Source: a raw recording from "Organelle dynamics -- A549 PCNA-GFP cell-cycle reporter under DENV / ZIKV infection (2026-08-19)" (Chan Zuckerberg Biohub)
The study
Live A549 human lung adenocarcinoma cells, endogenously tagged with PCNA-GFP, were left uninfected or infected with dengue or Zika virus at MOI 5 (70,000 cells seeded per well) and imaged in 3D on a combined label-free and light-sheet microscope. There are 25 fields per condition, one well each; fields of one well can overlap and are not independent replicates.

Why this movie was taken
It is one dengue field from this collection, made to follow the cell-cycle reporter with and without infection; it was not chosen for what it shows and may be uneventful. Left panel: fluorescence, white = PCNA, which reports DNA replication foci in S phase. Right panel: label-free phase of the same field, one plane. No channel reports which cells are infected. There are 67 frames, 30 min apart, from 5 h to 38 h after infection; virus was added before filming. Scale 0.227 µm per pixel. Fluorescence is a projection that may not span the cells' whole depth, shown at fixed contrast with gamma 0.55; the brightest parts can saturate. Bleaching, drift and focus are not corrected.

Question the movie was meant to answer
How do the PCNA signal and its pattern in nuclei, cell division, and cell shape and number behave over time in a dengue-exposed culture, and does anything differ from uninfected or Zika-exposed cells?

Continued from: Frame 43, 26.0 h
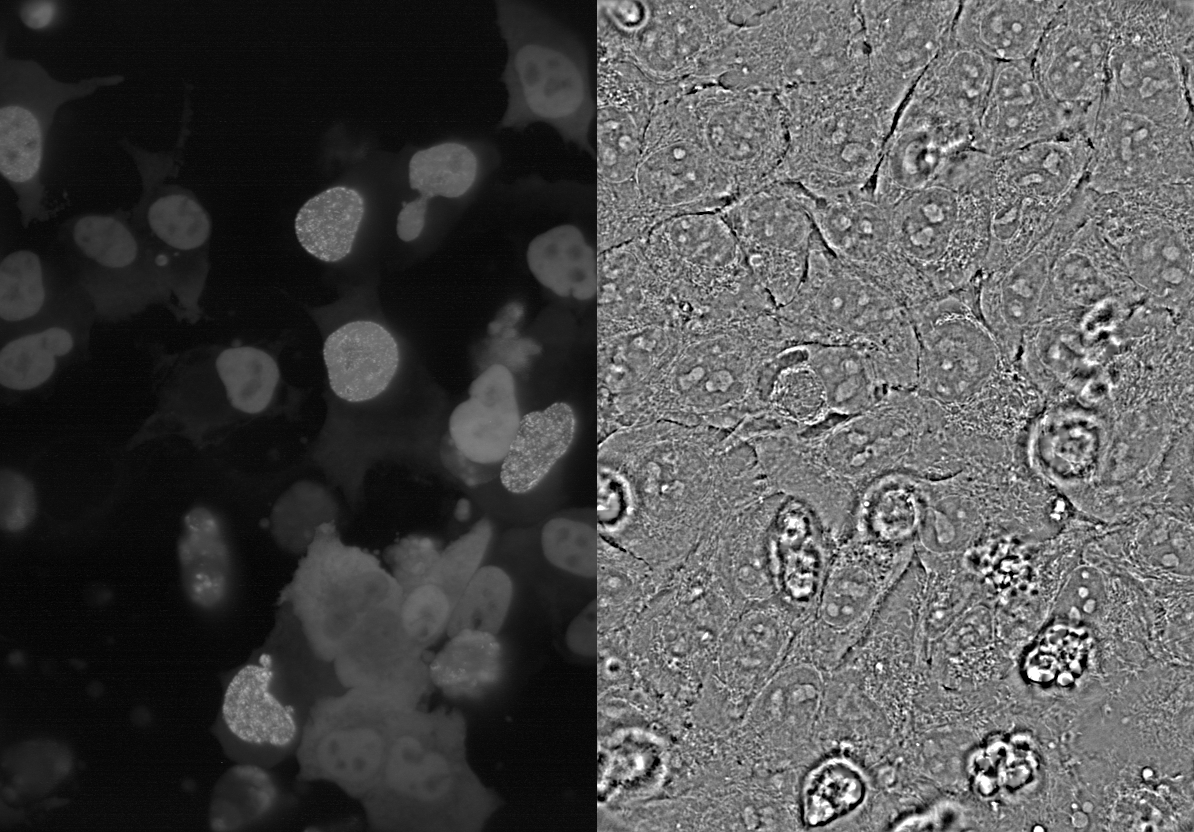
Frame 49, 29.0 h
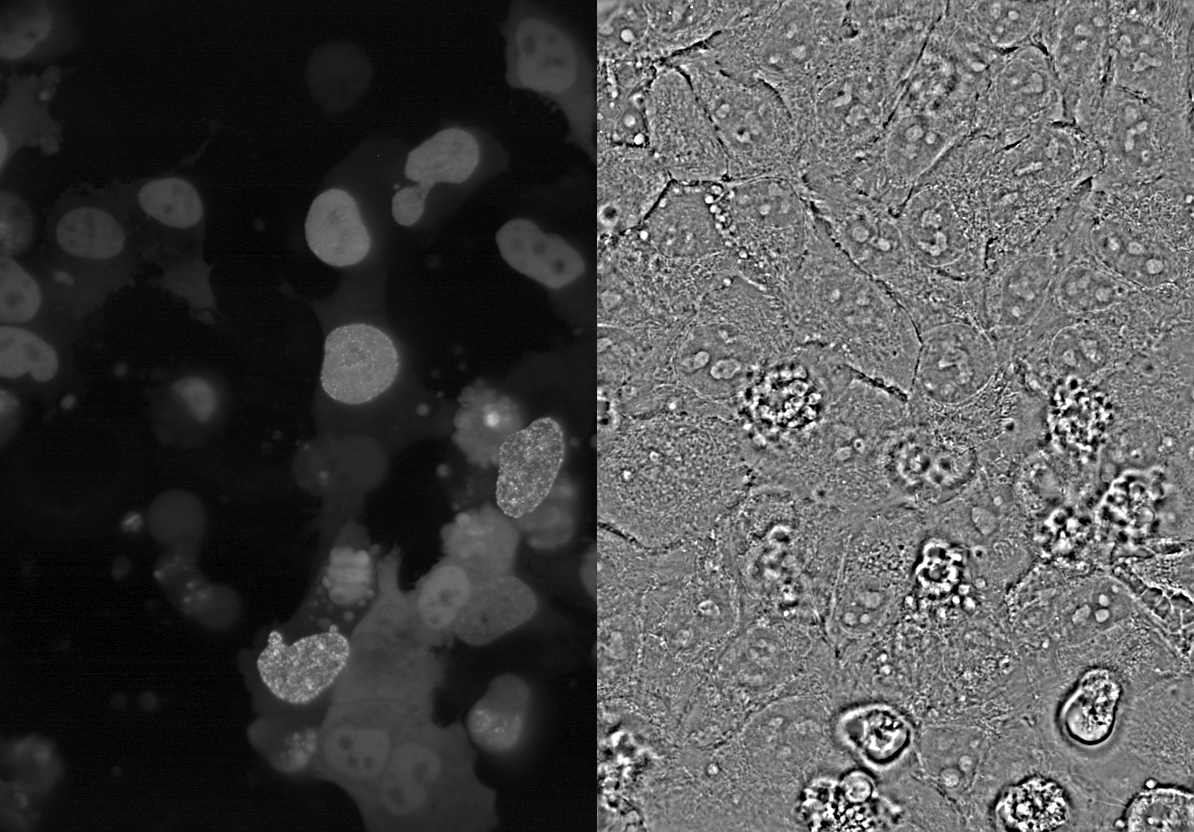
Apoptosis now removes cells faster than division visibly replaces them: at least three more tagged cells collapse, and I see no clear tagged mitosis. The bilobed nucleus condenses by 26.5 h and is in pieces by 27.0 h, so it probably died in G2. In the lower-central cluster, part of the PCNA-spread sheet collapses into spikes and blebs by 27.0 h, fitting death after failed mitotic exit, though overlap hides which cell it is. The left-central cell's clear, PCNA-excluding pockets widen around a dense perinuclear mass at 26.5-27.0 h, then give way to granules. Its smooth nucleus is intact at 28.5 h and a shrunken remnant in a knobbly cell by 29.0 h, so vacuole-like swelling preceded this death by about 3 h.

Survivors still cycle. An untagged cell at upper left rounds with a metaphase-like band at 28.5 h and has divided by 29.0 h. The unlobed upper sister loses its foci by 26.5 h and stays smooth: about 11 h of replication, again without a coarse stage. A cluster nucleus gains faint speckle at 28.0 h that weakens by 29.0 h, so S entry is uncertain. Two other nuclei coarsen as S advances; one carries PCNA-containing buds, suggesting nuclear instability. Dengue killing is plausible, but unproven.

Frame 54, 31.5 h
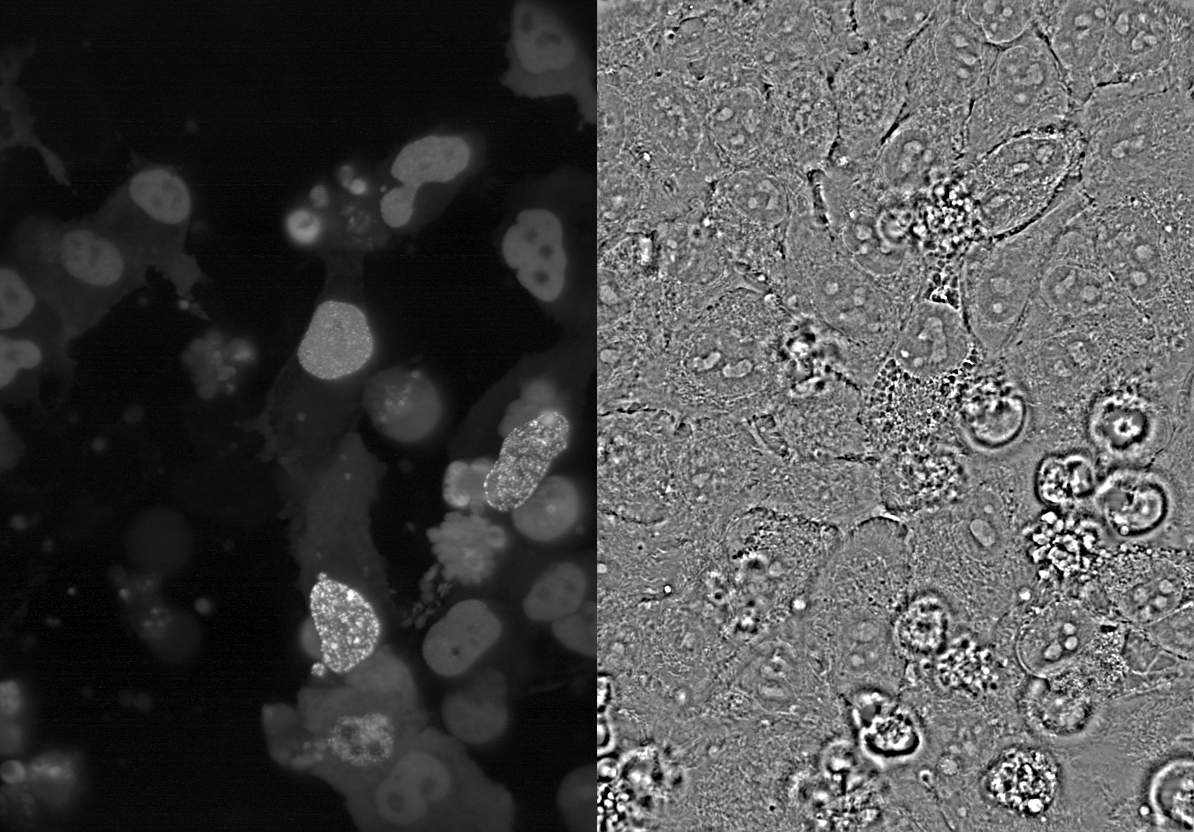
Apoptosis now takes cells that had recently stopped replicating. The unlobed upper sister, smooth since 26.5 h, is intact at 30.0 h and in PCNA-containing pieces by 30.5 h, so it probably died without dividing; its lobed sister survives. Part of the PCNA-spread sheet blebs by 30.0 h. The cluster's left nucleus, the last daughter of the slow 14.0 h division, holds its outline while its cell retracts at 31.0 h, then is lost in a blebbing body by 31.5 h, leaving retraction debris. Several older remnants become smooth spheres, probably secondary necrosis.

The two coarse nuclei keep replicating, the budded one with brighter foci as its cell extends upward. A smooth nucleus in the remaining sheet, one of the 16.0 h daughters, gains patchy foci from 29.5 h, probably entering S about 13 h after its delayed mitotic exit, although overlying debris could mimic this. The surviving right-hand cluster nucleus shows only weak granularity, so it has not clearly entered S.

Untagged cells still divide: rounded cells with metaphase-like bands appear at 29.5 and 31.0 h, and a top cell contracts, then forms two bodies at 31.0 h. Viral killing remains plausible but unproven.

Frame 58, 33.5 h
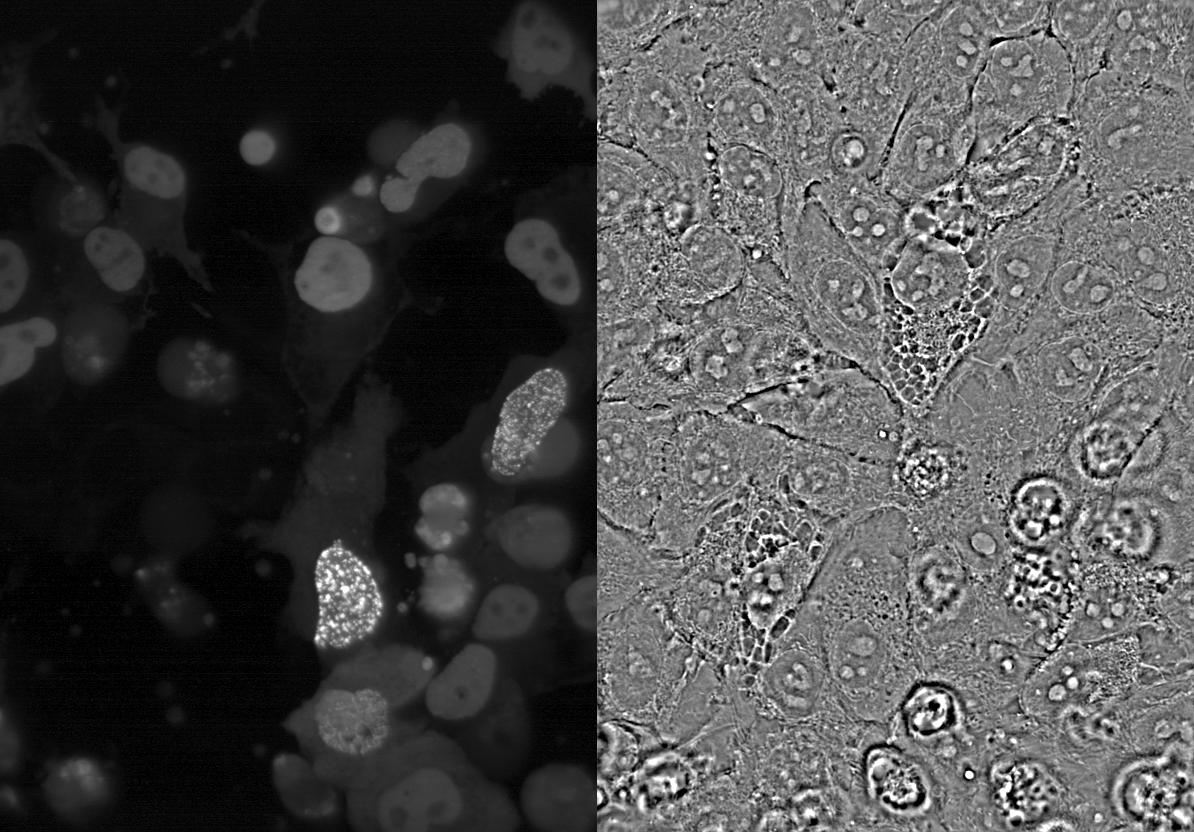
Vacuolation now becomes extensive: two cells fill with cytoplasmic vacuoles. In the central cell, the fine granules below the nucleus at 31.5 h become progressively larger, and by 33.5 h a honeycomb crowds a tapering, retracted body. An apparently untagged cell at lower left goes the same way from 32.0 h. Swollen ER or endosomes could produce this. ER-derived vacuoles precede paraptosis-like death in Zika-infected cells (PMC6971992), but vacuoles also follow other stress, so dengue remains a guess.

The central nucleus loses its remaining fine speckle by 32.0 h and stays smooth, while neighbouring foci remain sharp, so PCNA has left the chromatin. It had carried speckle since about 7 h, longer than the roughly 14-20 h S phases of uninfected cells here, and never showed a coarse stage, so this looks more like abandoned replication than completed S.

The two coarse nuclei still gain larger foci, advancing through S. The sheet nucleus's speckle becomes more even, strengthening S over overlying debris.

Older remnants round up and drift; one dim sphere leaves by 32.0 h. I see no clear new tagged collapse or mitosis, and phase shows the untagged layer still largely intact.

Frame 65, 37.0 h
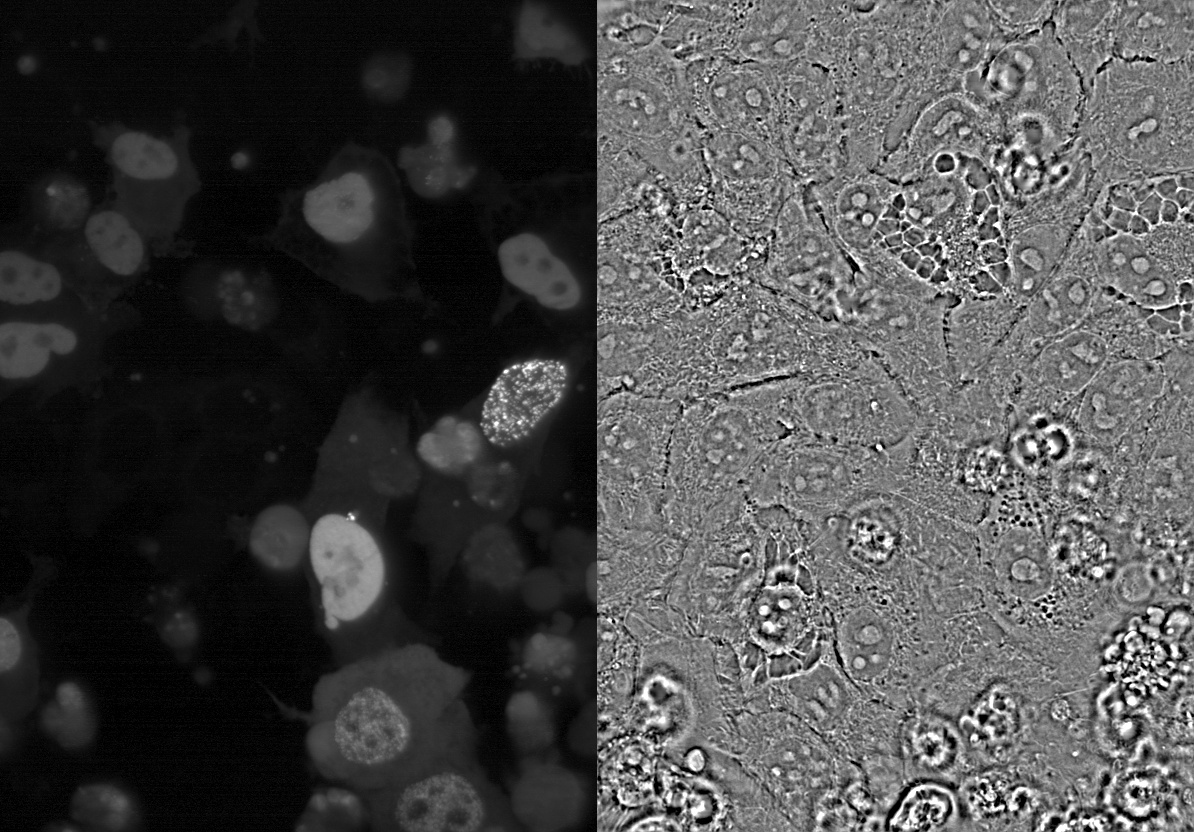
Replication reaches an orderly end in one cell while others die or vacuolate. The budded nucleus gathers PCNA into fewer, larger foci at 34.5-35.0 h over a rising diffuse background, and is smooth by 35.5 h, as expected when the last heterochromatin forks finish and free their clamps. Having entered S at 18.5 h, it took about 17 h, within the roughly 14-20 h of uninfected cells here, so its replication was neither blocked nor clearly prolonged; tiny foci persist at the bud, which may finish later. The other coarse nucleus is still replicating, and a second sheet nucleus gains foci by about 35 h, entering S.

The lobed upper sister, smooth since 22.0 h, has fragmented by 34.0 h, so both sisters died without dividing. Several smooth nuclei at lower right also disappear or break up amid knobbly remains.

Vacuolation spreads to tagged cells at the right edge by 35.0 h and upper left by 36.5-37.0 h. The central cell's vacuoles enlarge and probably indent its nucleus, yet it survives, so vacuolation is not immediately lethal. An untagged cell rounds at 34.5 h with a metaphase-like band, so mitotic entry continues. Viral cause remains unproven.

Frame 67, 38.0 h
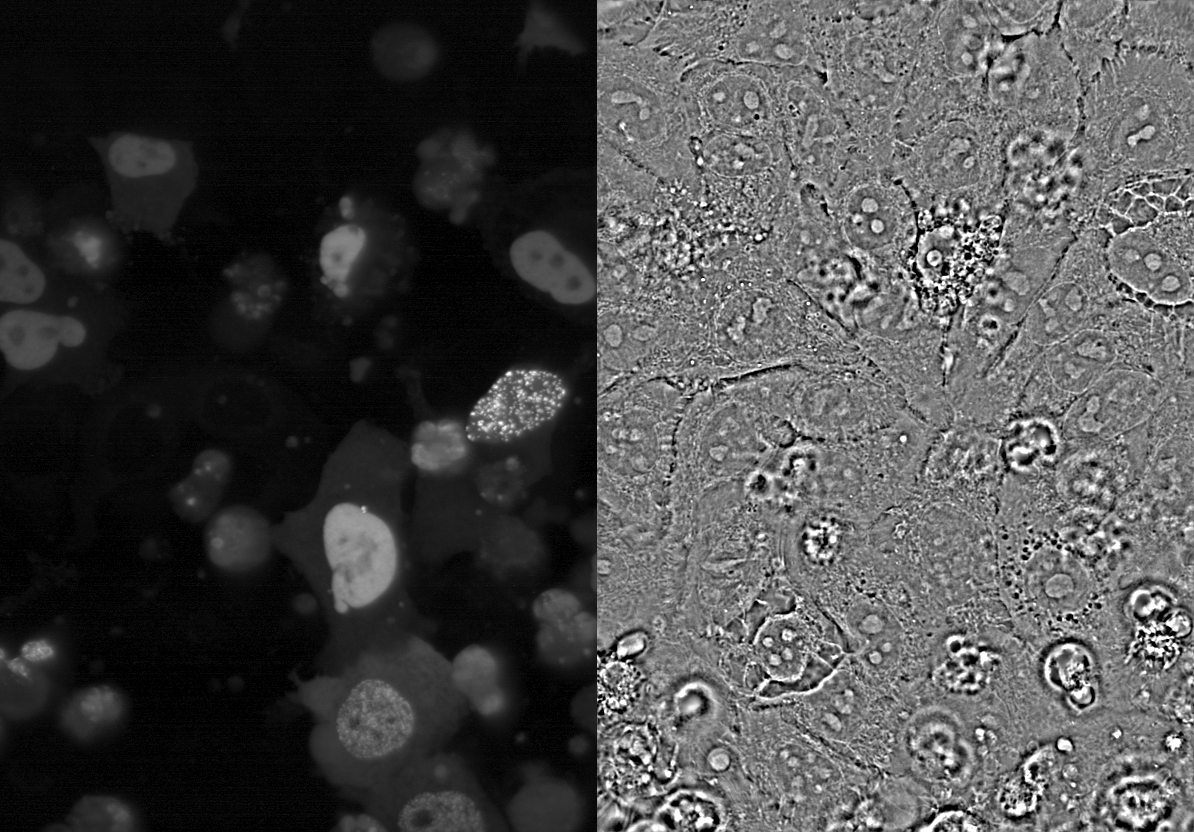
Vacuolation now gives way to death: two tagged vacuolated cells collapse within an hour. The central cell, still spread around its honeycomb at 37.0 h, has contracted into a dense granular mass by 37.5 h, and its PCNA-bright nucleus shrinks and carries buds by 38.0 h. The upper-left cell follows the same course, its nucleus reduced to a small clump. The central cell thus survived about 6 h after vacuoles became visible, so vacuolation looks like a stage before death there, though not proof of its cause. The right-edge and lower-left vacuolated cells persist. A smooth nucleus at the left edge also condenses, then breaks into bright pieces by 38.0 h, fitting apoptosis.

Replication continues in survivors: the other coarse nucleus keeps its late-S foci and the two sheet nuclei stay speckled. The budded nucleus remains smooth and unbroken about 2.5 h after finishing S, probably in G2.

The layer ends with scattered death alongside continuing S phase. Dengue stress fits, but only infection markers and replicate wells could establish it.

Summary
PCNA clamps polymerases to replicating DNA, so tagged nuclei show foci in S phase and turn smooth when forks finish. From 5 to about 16 h the layer cycled asynchronously. Late-S nuclei usually lost most foci within 30-60 min, G2 could be as short as 1.5-2 h, and mitosis took about an hour, PCNA spreading through the cell and returning to daughter nuclei. Daughters born at 14.0 and 16.0 h regained distinct nuclei only 3-6 h later; the first pair died, while at least one of the second later entered S.

Apoptosis-like deaths began at 17.0-17.5 h, rose around 20-21 h and continued to the end, taking replicating and smooth nuclei alike. The last clear tagged mitotic entry was at 23.5 h, and its exit looked slow; untagged cells still entered mitosis at 28.5-34.5 h. Some remnants became dim spheres, probably secondary necrosis. One cell opened clear pockets by 26.0 h and died at 29.0 h. Honeycomb vacuoles grew in others from about 31.5 h, and two collapsed at 37.5-38.0 h. Survivors still held S-phase foci at 38.0 h, and much of the untagged layer looked intact.

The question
Partly. Replication is not blocked: one nucleus entered S at 18.5 h, coarsened and finished at 35.5 h, about 17 h. Three uninfected nuclei followed through S took about 14-20 h. Tagged divisions become rare as death accumulates, and intact tagged nuclei fall from roughly two dozen at 5.0 h to eight or nine at 38.0 h, although movement across edges blurs this. Cells change from flat to blebbed, fragmented or vacuolated.

In three uninfected fields from one well I saw no comparable tagged die-off, and in one, tagged mitoses continued to 37.5 h. A second dengue field, from the same well, filled with remnants from about 22.5 h, and the Zika field also gained dead spheres. This favours infection-linked death. It does not prove it: there is one well per condition, the uninfected fields were sparser, and infected cells are unmarked.

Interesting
1. Tagged cells seem to die more than untagged neighbours. Light damage through GFP alone is less likely, because tagged uninfected cells survived the same imaging; clonal sensitivity, different infection rates and easier detection remain. Low confidence. Test by staining tagged and untagged cells for viral antigen.

2. Vacuoles preceded collapse by about 6 h in the central cell and 3 h in an earlier one, while other vacuolated cells persisted. Zika can cause ER-derived vacuoles and paraptosis-like death (PMC6971992); whether dengue does so here is unknown. Test with ER and endosome markers, dengue NS3 or E staining, and inhibitors of vacuolation or caspases.

3. Both upper sisters (22.0 and 26.5 h) and the central nucleus (by 32.0 h) lost their foci without the coarse late stage seen in the three uninfected nuclei followed to the end of S. All three cells later collapsed or fragmented. They may have abandoned replication before dying. Moderate confidence in the pattern, low in the cause. Test with an EdU pulse and DNA content in dengue and mock cells.

